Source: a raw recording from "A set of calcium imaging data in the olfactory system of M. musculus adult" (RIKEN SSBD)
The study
The collection holds in vivo two-photon calcium recordings from the adult mouse olfactory system (sensory neurons, their axon terminals in glomeruli, and mitral/tufted cells), made to compare activity during nasal airflow and during odors at several dilutions.

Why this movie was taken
It is one trial of a concentration series that also has blank trials and a valeraldehyde mixture. A tracheotomized mouse gets artificial sniffing, one cycle per 0.6 s (inferred). GCaMP3 reports calcium in mitral/tufted cells, probably their dendrites in glomeruli (inferred). Odor: a mixture containing benzaldehyde, 1:2700 (from the file label; proportions unknown). Odor onset was not recorded; about 55 s is inferred from other trials of the series, and the offset is unknown. Both panels show the same 509 x 24 µm strip. Top: fluorescence (gray). Bottom: dF/F against the mean of 48-53 s, blurred by 4 µm: black no change, red +30%, yellow +80%, white +150% or more, blue -25%, cyan -50%. 207 frames, 0.106 s apart, each the mean of 3 scans, cover 48.0-69.8 s of a 73 s recording. No motion or bleaching correction; only a narrow strip is seen.

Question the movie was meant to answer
Does calcium in the strip change during the trial with this odor dilution, and if so where, when and in which direction, and does it follow the sniff cycle?

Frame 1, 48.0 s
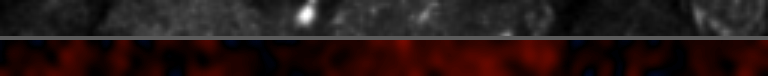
The strip crosses the olfactory bulb at a depth where mitral and tufted cells probably spread their apical dendritic tufts inside glomeruli. Each glomerulus gathers axons from sensory neurons expressing the same odorant receptor. Their glutamate depolarizes the tufts, calcium enters through voltage-gated channels and NMDA receptors, and GCaMP3 brightens. Periglomerular and short-axon cells feed back inhibition, so an odor can excite some glomeruli and suppress others. In other work, airflow alone can drive this circuit, partly because many sensory neurons are mechanosensitive, so the artificial sniff may impose a rhythm before any odor arrives. The trial asks what a 1:2700 benzaldehyde-containing mixture adds to that.

GCaMP3 outlines several finely mottled neuropil territories, probably separate glomeruli, divided by dimmer tissue. A compact, very bright profile between two of them could be a juxtaglomerular tufted cell body or a thick dendrite; its brightness reflects indicator content as much as calcium.

About 7 s before the inferred odor onset, the tissue is near rest but not silent: calcium sits modestly above the baseline mean, by less than about 30%, most clearly in the central territory and weakly in the dim one beside it. This could be one phase of sniff-driven activity, spontaneous firing, or slight tissue movement; a single frame cannot separate them.

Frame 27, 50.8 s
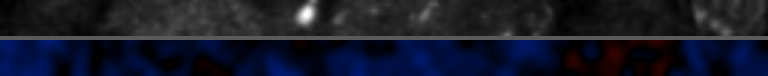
Before any odor is expected, calcium in the glomerular neuropil swings regularly around rest instead of drifting. The slight elevation at 48 s is the top of the first of five cycles: the tufts peak near 48.1, 48.7, 49.3, 49.9 and 50.4 s and are low near 48.4, 49.0, 49.6, 50.2 and 50.8 s. The 0.6 s spacing equals the inferred artificial sniff. From trough to peak the central territory changes by about 14%, the broad glomerulus by about 7%.

If the swing is neural, each air pulse probably excites sensory neurons mechanically, their axons release glutamate onto the tufts, and calcium clears between pulses. Most territories move together, as a shared airflow drive would predict. The dim territory beyond the central one swings by only about 5% and peaks roughly 0.1 s later, so it can look opposed; slower drive would explain this better than inhibition. The bright profile shifts sideways by a small fraction of a micrometre at most, but small axial movement with each sniff could still mimic the rhythm. No glomerulus shows a sustained response.

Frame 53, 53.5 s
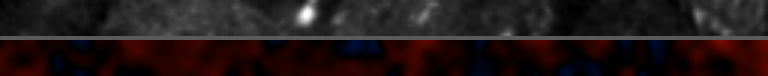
Glomerular calcium keeps swinging around rest with no net gain, and no odor is expected yet. The tufts peak near 51.1, 51.7, 52.2, 52.9 and 53.4 s and fall below rest between these times, so the 0.6 s rhythm of the artificial sniff continues cycle by cycle. All swings stay within about 10% of rest. The largest is in the central territory, around its bright oblique process.

The compact bright profile changes by only about 3% while the neuropil around it rises and falls by 7-14%. Since little of the profile is saturated, this argues against a shared brightness artifact and favors synaptic drive to the tufts, probably airflow-evoked, though axial movement remains possible. The dim territory joins each rise weakly and about 0.1 s late, which suggests slower or weaker drive there, not inhibition.

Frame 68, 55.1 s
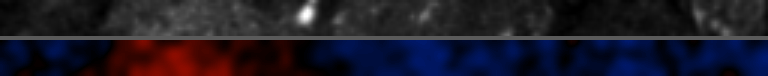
The territories rise and fall together through a shared peak at 54.7 s and a trough at 55.0 s, then one breaks away. The broad glomerulus across the compact profile from the central one still follows the common trough, but by 55.1 s its calcium has climbed from about 6% below rest to 10% above, over most of its width, while its neighbours sit below rest. This selectivity, close to the inferred odor onset, suggests the mixture is reaching sensory neurons whose receptor binds one of its components, so their glutamate depolarizes this glomerulus's tufts. A shared airflow drive or brightness artifact would not favor one territory, and in the series' blank trial this glomerulus is still below rest at this time. A single elevated frame is not yet a response.

The central territory's trough reaches about 13% below rest at 55.0 s, slightly deeper than the 9-10% of recent cycles. It is shared by its neighbours and comes before the broad glomerulus brightens, so lateral inhibition need not be invoked.

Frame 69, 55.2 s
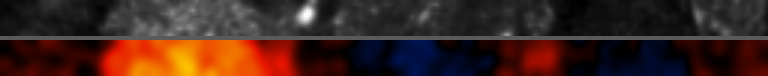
The broad glomerulus is now clearly responding: in about 0.1 s calcium across its tufts jumps from roughly 10% to 50% above rest, well beyond any pre-odor swing. The rise fills the whole territory and falls off steeply at its neuropil border, with a weaker flank (about 24%) toward the compact profile. That fits one receptor's axons releasing glutamate together onto tufts that share a glomerulus, with gap junctions and glutamate spillover probably helping to recruit them. So steep a rise, given GCaMP3's slow kinetics, suggests a synchronous burst, and its confinement argues against movement. In the blank trial this glomerulus is still at rest at this moment, so the burst is probably odor-driven.

The central territory stays below rest but less so than at 55.1 s, so there is no sign of deepening lateral inhibition. Its far edge, bordering the dim territory, rises to about 16%, just beyond its earlier swings; this may be a separate, weaker responding glomerulus. Whether the response follows the sniff needs the next cycle.

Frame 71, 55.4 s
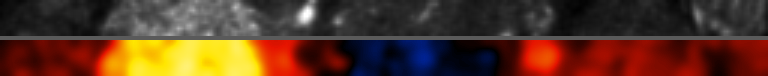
The broad glomerulus is nearing a first peak: its tufts climb to about 80% above rest by 55.3 s, then gain little more (about 86%) by 55.4 s. The slowing probably means that the first burst of sensory glutamate is waning, though GCaMP3's kinetics blur the timing. In the blank trial the same moments bring only about 10%, so most of this burst is odor-driven.

The small territory at the central territory's far edge reaches about 32% and holds there, twice its blank level, so it counts as a second, weaker responder. The dim territory beyond it turns from slightly below rest to about 17% above, outside its pre-odor range. The blank shows a rise nearly as large there, so the delivery itself, perhaps through a change in airflow, could cause it.

The central territory stays below rest although its rhythm predicted a peak near 55.3 s; in the blank it reaches about 12% at that time. Missing that peak makes lateral inhibition through periglomerular or short-axon cells plausible, but the dip is no deeper than ordinary troughs, so another cycle is needed.

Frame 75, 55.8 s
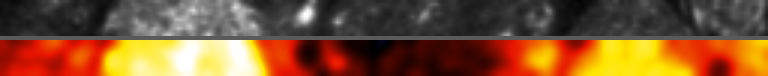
A second burst of input reaches the bulb and recruits more glomeruli, though not all of it need be odor. Calcium in the broad glomerulus eases slightly at 55.5 s, then climbs from 55.6 s to about 120% above rest by 55.8 s. This second rise starts roughly 0.5 s after the first, which fits the sniff cycle, and it builds on calcium that has barely cleared.

The dim territory jumps from 25% to nearly 80% within 0.2 s, filling a sharply bounded domain, so it is probably a weakly labelled glomerulus. The small responder climbs to about 55%, the mottled glomerulus beyond the dim one to about 45%, and the territory on the broad glomerulus's outer side to about 30%. In the blank trial the same territories also step up in this sniff, at about half these levels, so their late recruitment probably follows the delivery, through stronger airflow, solvent or traces of odor, with the mixture adding to it. Airflow alone excites sensory axons in many glomeruli in other work [PMC13116878].

The central territory only edges above rest, to about 7%, whereas it reaches over 20% in the blank. Lateral inhibition from odor-driven neighbours could hold it down, though one blank is thin evidence.

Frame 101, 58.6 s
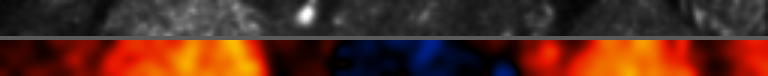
The active glomeruli now part ways: the broad one wanes while the weakly labelled one keeps responding, each following every 0.6 s sniff. Peaks in the broad glomerulus fall from about 120% at 55.9 s to 93% at 57.0 s and 76% at 58.2 s, and its troughs from 93% to about 47%. The weakly labelled glomerulus peaks at 80-90% throughout, with troughs near 50%, and the mottled one holds peaks near 40-45%. Such selective waning argues against bleaching or simple odor loss. Sensory neuron adaptation, which dominates after longer odor exposures [PMC4585128], or GABAergic feedback onto their terminals is more likely, though components reaching the nose at different rates could contribute. The small responder also weakens, from about 56% to 37%.

The blank trial shows a shared, sniff-modulated elevation over the same seconds. Against it, the broad and weakly labelled glomeruli carry roughly twice the calcium, so an odor response is clear there, but the mottled one exceeds it only modestly.

The central territory peaks at 8-12% and dips just below rest, much as before odor, while in the blank its peaks reach 24-30%. This keeps relative lateral inhibition plausible without any absolute suppression.

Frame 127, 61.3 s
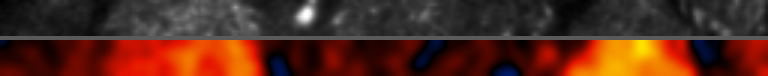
The odor response holds a plateau until about 60.7 s and then begins to collapse. In the broad glomerulus sniff peaks stay at about 66-71% and troughs at 35-38%, so its early waning had stopped; the 61.1 s peak is lower, about 57%, and by 61.3 s calcium is already down to about 37%. The small responder and the mottled glomerulus peak at about 30% and 40% until 60.6 s, then drop to 10-12% by 61.3 s. The central territory keeps its swing, from about 5% below rest to 10% above, so airflow pulses probably continue. The blank trial's shared elevation also ends after about 61.4 s, which suggests that the delivery itself is being switched off, rather than adaptation.

The weakly labelled glomerulus peaks at 73-78% through the plateau and falls to 56% at 61.3 s, less steeply for its size than the small and mottled ones. Its drive may leave the receptors more slowly, or its tufts may stay excited longer.

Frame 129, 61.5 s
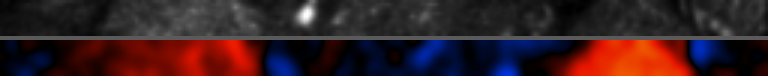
The glomeruli drop together, and those that had responded fall through the floors they held during the odor plateau. Within about 0.2 s the broad glomerulus goes from about 37% to 18% above rest, below its earlier troughs of 35-38%, and the weakly labelled one from 56% to 35%, below its troughs of 41-49%. The small responder and the mottled glomerulus reach rest or just below it, where their troughs had stayed near 15-18%. The central territory slips from 6% above rest to 4% below, a swing no larger than before odor. The airflow rhythm therefore explains only part of the fall; the rest is loss of the sustained response. The blank trial loses its shared elevation at about the same time, so the end of the delivery is the likeliest cause, although its time was not recorded.

The weakly labelled glomerulus still holds the most calcium and had already cleared to near 10% in the blank, which supports a longer-lasting odor response there. Slight axial movement could add to the shared part of the drop.

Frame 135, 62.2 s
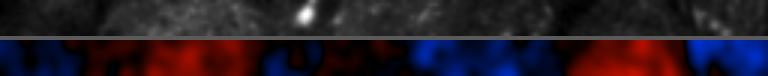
The glomeruli pass through one full sniff cycle while the odor response decays beneath it. Calcium bottoms out at 61.7 s, rises within about 0.2 s to a shared peak at 61.9 s, and clears over the next 0.3 s, so the lows are roughly 0.6 s apart. The broad glomerulus rises from 14% to 33% and the unresponsive central territory from about 4% below rest to 13% above, so airflow probably drives much of this pulse. The broad glomerulus's swing is nevertheless larger than in the blank trial, so some odor drive may remain.

The weakly labelled glomerulus peaks at only about 30%, and by 62.2 s it holds about 15% and the broad one about 10%. In the blank both are near rest by now. A short odor tail therefore remains in each, and the common timing of the collapse favors shutoff over adaptation.

The mottled glomerulus largely misses the shared peak and sinks to about 12% below rest. It sinks by about 8% in the blank as well, so clearing after the delivery ends, or slight axial drift, explains this better than odor-specific inhibition or afterhyperpolarization.

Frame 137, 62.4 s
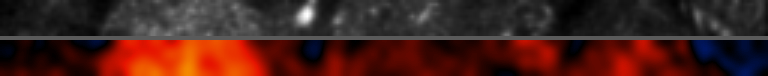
The broad glomerulus receives a fresh burst of excitation, stronger than the shared sniff swing around it. Its tufts go from about 10% above rest at 62.2 s to 20% at 62.3 s and 38% by 62.4 s, already slightly above the 61.9 s peak. The timing fits the next sniff cycle, but the central territory gains only about 12% and the small responder about 20%, and in the blank trial the broad glomerulus gains only a few percent and stays near rest at this stage. Airflow alone therefore cannot explain the pulse. Sensory neurons feeding the broad glomerulus are probably still releasing extra glutamate, from residual odor or partial recovery from adaptation; rebound excitation of its tufts is another possibility.

The weakly labelled glomerulus stays patchy near 15%, so it no longer outlasts the broad one. The mottled glomerulus moves from about 12% below rest to 3% below, following the rising phase like its neighbours. The renewed drive does not contradict odor shutoff, because residual odor could outlast the delivery; the coming peaks should help decide.

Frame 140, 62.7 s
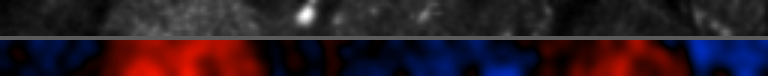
The glomeruli enter another clearing phase of the sniff cycle, but the two main responders keep calcium above rest. The broad glomerulus holds about 38% through 62.5 s, then drops to about 19% by 62.7 s. Over the same time the central territory goes from about 8% above rest to 5% below, and the small responder falls from 16% to near rest. The common fall fits tuft calcium being cleared between airflow-driven bursts.

The broad glomerulus is still well above its 62.2 s trough of about 10%, so its response did not visibly decay over this cycle. In the blank trial it lies at or below rest here, so residual odor input or prolonged tuft excitation, not airflow, probably sustains it. The weakly labelled glomerulus did join this pulse, reaching about 20% at 62.5 s, slightly later than the broad one, and falling less.

The mottled glomerulus goes from about 3% below rest to 10% below. Its dips follow the sniff, and in the blank it also swings from slightly above rest to 6% below, so odor-specific inhibition need not be invoked; slight axial movement could deepen them.

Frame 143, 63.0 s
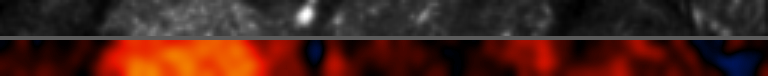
The broad glomerulus receives another sniff-timed burst, and its response is beginning to rebuild instead of decaying. Its trough at 62.8 s, about 15% above rest, is higher than the 10% at 62.2 s, and its tufts then climb to roughly 43% by 63.0 s, above the 38% of the last pulse. The central territory goes from about 6% below rest to 5% above, and the small responder from near rest to about 19%. Relative to calcium signal at the trough, the broad glomerulus gains about twice as much as the central one, and in the blank trial its swing is about a third of this size. The pulse is therefore paced by airflow but enlarged by something the odor left behind, such as residual odor acting on sensory neurons that recover from adaptation.

The weakly labelled glomerulus stays near 10%, hardly joining yet; it lagged the others by about 0.1 s before odor too, which argues against a uniform brightness artifact. The mottled glomerulus recovers to about rest, so it simply follows the sniff from a slightly lowered level.

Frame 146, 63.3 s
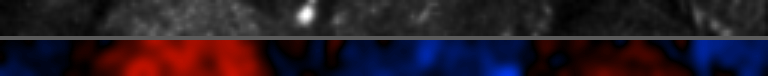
The glomeruli clear calcium together after the sniff burst, and the broad glomerulus stops at a slightly higher floor than before. Its tufts ease from about 43% to 39% above rest by 63.1 s, drop fastest by 63.2 s, and reach about 18% by 63.3 s. The central territory falls from 5% above rest to 7% below, and the small responder to near rest. Relative to signal at the peak, the broad glomerulus loses about 18% and the central territory about 12%, so the clearing is shared but the broad glomerulus had more to clear. Its floor has crept up over the last three troughs, from about 10% to 15% and 18%, while in the blank trial it lies several percent below rest. Lingering or rebuilding odor-related excitation explains this better than a simple decay.

The weakly labelled glomerulus again peaks late, at about 13% at 63.1 s, before fading to about 4%. The repeated lag favors slower synaptic drive there over one common movement, though the gain is small. The mottled glomerulus sinks again to about 8% below rest, in phase with the clearing and about as far as in the blank.

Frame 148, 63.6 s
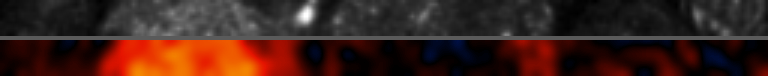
The broad glomerulus receives another sniff-timed burst that is clearly its own. Calcium in its tufts rises from about 18% above rest at 63.3 s to 22% at 63.5 s, then jumps to roughly 42% by 63.6 s, already level with the 63.0 s pulse. The central territory only climbs from 7% below rest to about rest. Relative to signal at the trough, the broad glomerulus gains roughly twice as much, so airflow or movement common to both cannot account for the whole pulse. Residual odor acting on recovering sensory neurons could add drive. Mechanosensitive input specific to this glomerulus fits less well, because its pre-odor and blank swings are small.

The flank toward the compact profile also rises to about 22%, perhaps through dendrites of the same glomerulus or scattered light. The small responder gains about 16%. The weakly labelled glomerulus remains patchy near 4%, again not joining early, while the mottled one returns to rest in the rising phase.

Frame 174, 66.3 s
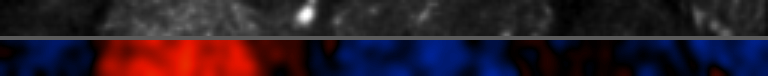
The broad glomerulus rebuilds its response after the odor plateau has ended, while most others settle at rest. Its sniff peaks grow from about 48% at 63.7 s to 57% at 64.9 s and 59% at 65.5 s, then ease to 52%; its troughs rise from about 20% to 28% and return to about 24% by 66.3 s. The central territory stays between about 6% above rest and 10% below, much as before odor, so airflow or movement alone cannot explain this. In the series the same glomerulus also regrows late at 1:900, to peaks near 80%, and more weakly at 1:8100, but not in the blank. Residual odor acting on sensory neurons that recover from adaptation fits this dependence on dose; rebound excitation of the tufts is an alternative, and simple decay fits poorly.

The small responder and the flank toward the compact profile keep peaks of about 20-30%, two to several times their blank levels, so the late drive is not confined to one territory, unless light or dendrites spread from the broad glomerulus to its flank. The weakly labelled glomerulus has faded to about rest, and the mottled one swings within its pre-odor range.

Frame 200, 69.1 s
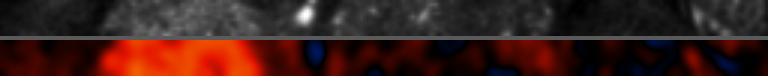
The broad glomerulus is still driven at every cycle, but its response is now declining again. Its sniff peaks fall from about 52% above rest at 66.7 s to 49% at 67.3 s, 39% at 68.5 s and 36% at 69.1 s, while the central territory reaches the same 2-5% throughout. Airflow therefore looks undiminished, and the loss is probably of odor-related excitation: residual odor clearing, or renewed adaptation of the sensory neurons. Its troughs sink in parallel, from about 23% at 66.4 s to 18% at 68.2 s and 16% at 68.8 s, so the decline runs over several cycles, although lingering excitation persists.

The flank toward the compact profile follows, from peaks near 24% at 67.3 s to 10-13%, consistent with dendrites of the same glomerulus or scattered light. The small responder also weakens, from about 20% to 14%. The weakly labelled glomerulus stays near rest, dipping below it only in the shared troughs.

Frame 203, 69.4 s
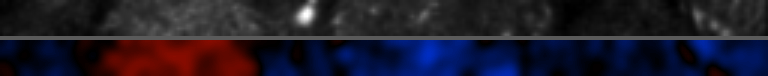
The glomeruli clear calcium together after the sniff burst, and the broad glomerulus settles at its lowest level since the trough that followed the odor plateau near 62.2 s. Its tufts go from about 36% above rest to 26% by 69.2 s and roughly 12% by 69.4 s. The central territory goes from about 3% above rest to 9% below, a normal trough for it. Relative to signal at the peak, the broad glomerulus loses about 17% and the central territory 12%, so this fall is mostly the airflow rhythm or slight axial movement.

The odor-related change is in the floor: the broad glomerulus's troughs have stepped down from about 23% at 66.4 s through 18% at 68.2 s and 16% at 68.8 s, while the central territory's trough is as deep now as then. With the falling peaks, this fits residual odor or lingering tuft excitation running down.

The small responder and the flank toward the compact profile slip to slightly below rest, as do the weakly labelled and mottled glomeruli, leaving elevated calcium essentially in the broad glomerulus.

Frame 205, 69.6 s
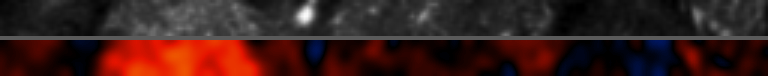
The broad glomerulus receives another sniff-timed burst, weaker than those before it. Calcium in its tufts climbs from about 12% above rest at 69.4 s to 21% at 69.5 s and roughly 32% at 69.6 s, short so far of the 36% reached at 69.1 s and the 39% before that. The odor-related drive is therefore still present but probably running down.

The central territory makes most of its rise in the first step, from about 9% below rest to 1% below, then gains only a few percent to reach its usual peak while the broad glomerulus keeps climbing. Shared airflow drive or axial movement can explain the early part, but the continued rise favors extra glutamate from the broad glomerulus's own sensory axons, most likely through residual odor.

The small responder recovers to about 11%, while the weakly labelled glomerulus stays at or just below rest, its odor response apparently over.

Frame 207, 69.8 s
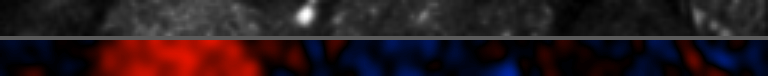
The glomeruli enter another clearing phase of the sniff cycle, and the broad glomerulus is still excited as the record ends, nearly 15 s after its response began. Its burst peaked at 69.6 s, at about 32%, the lowest of a series of falling peaks: its tufts ease to about 29% by 69.7 s, then drop to about 20% by 69.8 s. The central territory goes from 4% above rest to 3% below, and the small responder falls to about rest. Relative to their signal at the peak, the broad and central territories lose similar fractions, so this fall is probably the shared airflow rhythm or slight axial movement.

The weakly labelled glomerulus shows no late peak, which supports its odor response being over. The trial therefore shows selective excitation on top of a sniff-linked rhythm and of a broader rise that the blank also shows. Nothing is held below rest for long, but the central territory rose less than in the blank, so relative inhibition remains possible. Residual odor or prolonged tuft excitation could sustain the broad glomerulus; without the offset time, these cannot be separated.

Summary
Sensory axons expressing one odorant receptor converge on each glomerulus and release glutamate onto mitral/tufted dendrites, whose calcium GCaMP3 reports. Until 55.0 s calcium in all territories swung together every 0.6 s, within about 10% of rest, probably with airflow. At 55.1 s the broad glomerulus broke away, reaching about 50% above rest at 55.2 s and 120% at 55.9 s. The weakly labelled glomerulus rose in the next sniff, to almost 80%; the small and mottled territories rose to about 55% and 45%. The blank trial shows a smaller rise in the same territories from about 55.4 s, strongest from 55.8 s, so part of this recruitment comes with the delivery and not the mixture. The broad glomerulus waned to peaks near 68% while the weakly labelled one held 75-90% until 60.7 s, suggesting adaptation or presynaptic inhibition. Responses collapsed between 61.1 and 62.2 s, as in the blank, so delivery probably ended then. The broad glomerulus then rebuilt to peaks of 59% at 65.5 s and declined to 32% at 69.6 s.

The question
Yes, calcium changes. It rises strongly in the broad glomerulus from 55.1 s and in the weakly labelled one mainly from 55.6-55.8 s, both to about twice the blank or more; the small territory clearly exceeds the blank early and late, the mottled one only modestly. The mottled glomerulus's dips to 12% below rest near 62 s are nearly matched in the blank. The central territory never falls below its usual troughs for long, yet it peaks at 8-12% where the blank reaches 24-30%, so relative suppression is suggested by this single comparison. The 0.6 s rhythm runs through the whole trial and modulates every response. Without an airflow trace, neural locking is probable, not proven: sideways shifts are negligible, but axial movement is untested. Size rankings are uncertain, because uncorrected detector offset understates changes most in dim glomeruli.

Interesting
First, the broad glomerulus regrows from 62.2 to 65.5 s, after the shared response has ended. It does so more strongly at 1:900, more weakly at 1:8100, and not in the blank. Residual odor acting on sensory neurons that recover from adaptation fits best; tuft rebound is possible. I am confident of the regrowth, not the mechanism. Image axon terminals and tufts together while measuring odor in the nose.

Second, the central territory misses its sniff peak as the broad glomerulus first fires, and rises less than in the blank. In other work, stronger excitation goes with stronger suppression of other glomeruli [PMC11908152]. Confidence is moderate to low, since the blank's baseline drifts by several percent. Repeat blanks, then block GABA receptors locally.

Third, the blank itself excites most glomeruli from about 55.4 to 61.7 s. A flow step, solvent or odor traces in the line could do this. The response is clear; its cause is unknown. Measure flow and odor at the nostril, and repeat with a clean line.

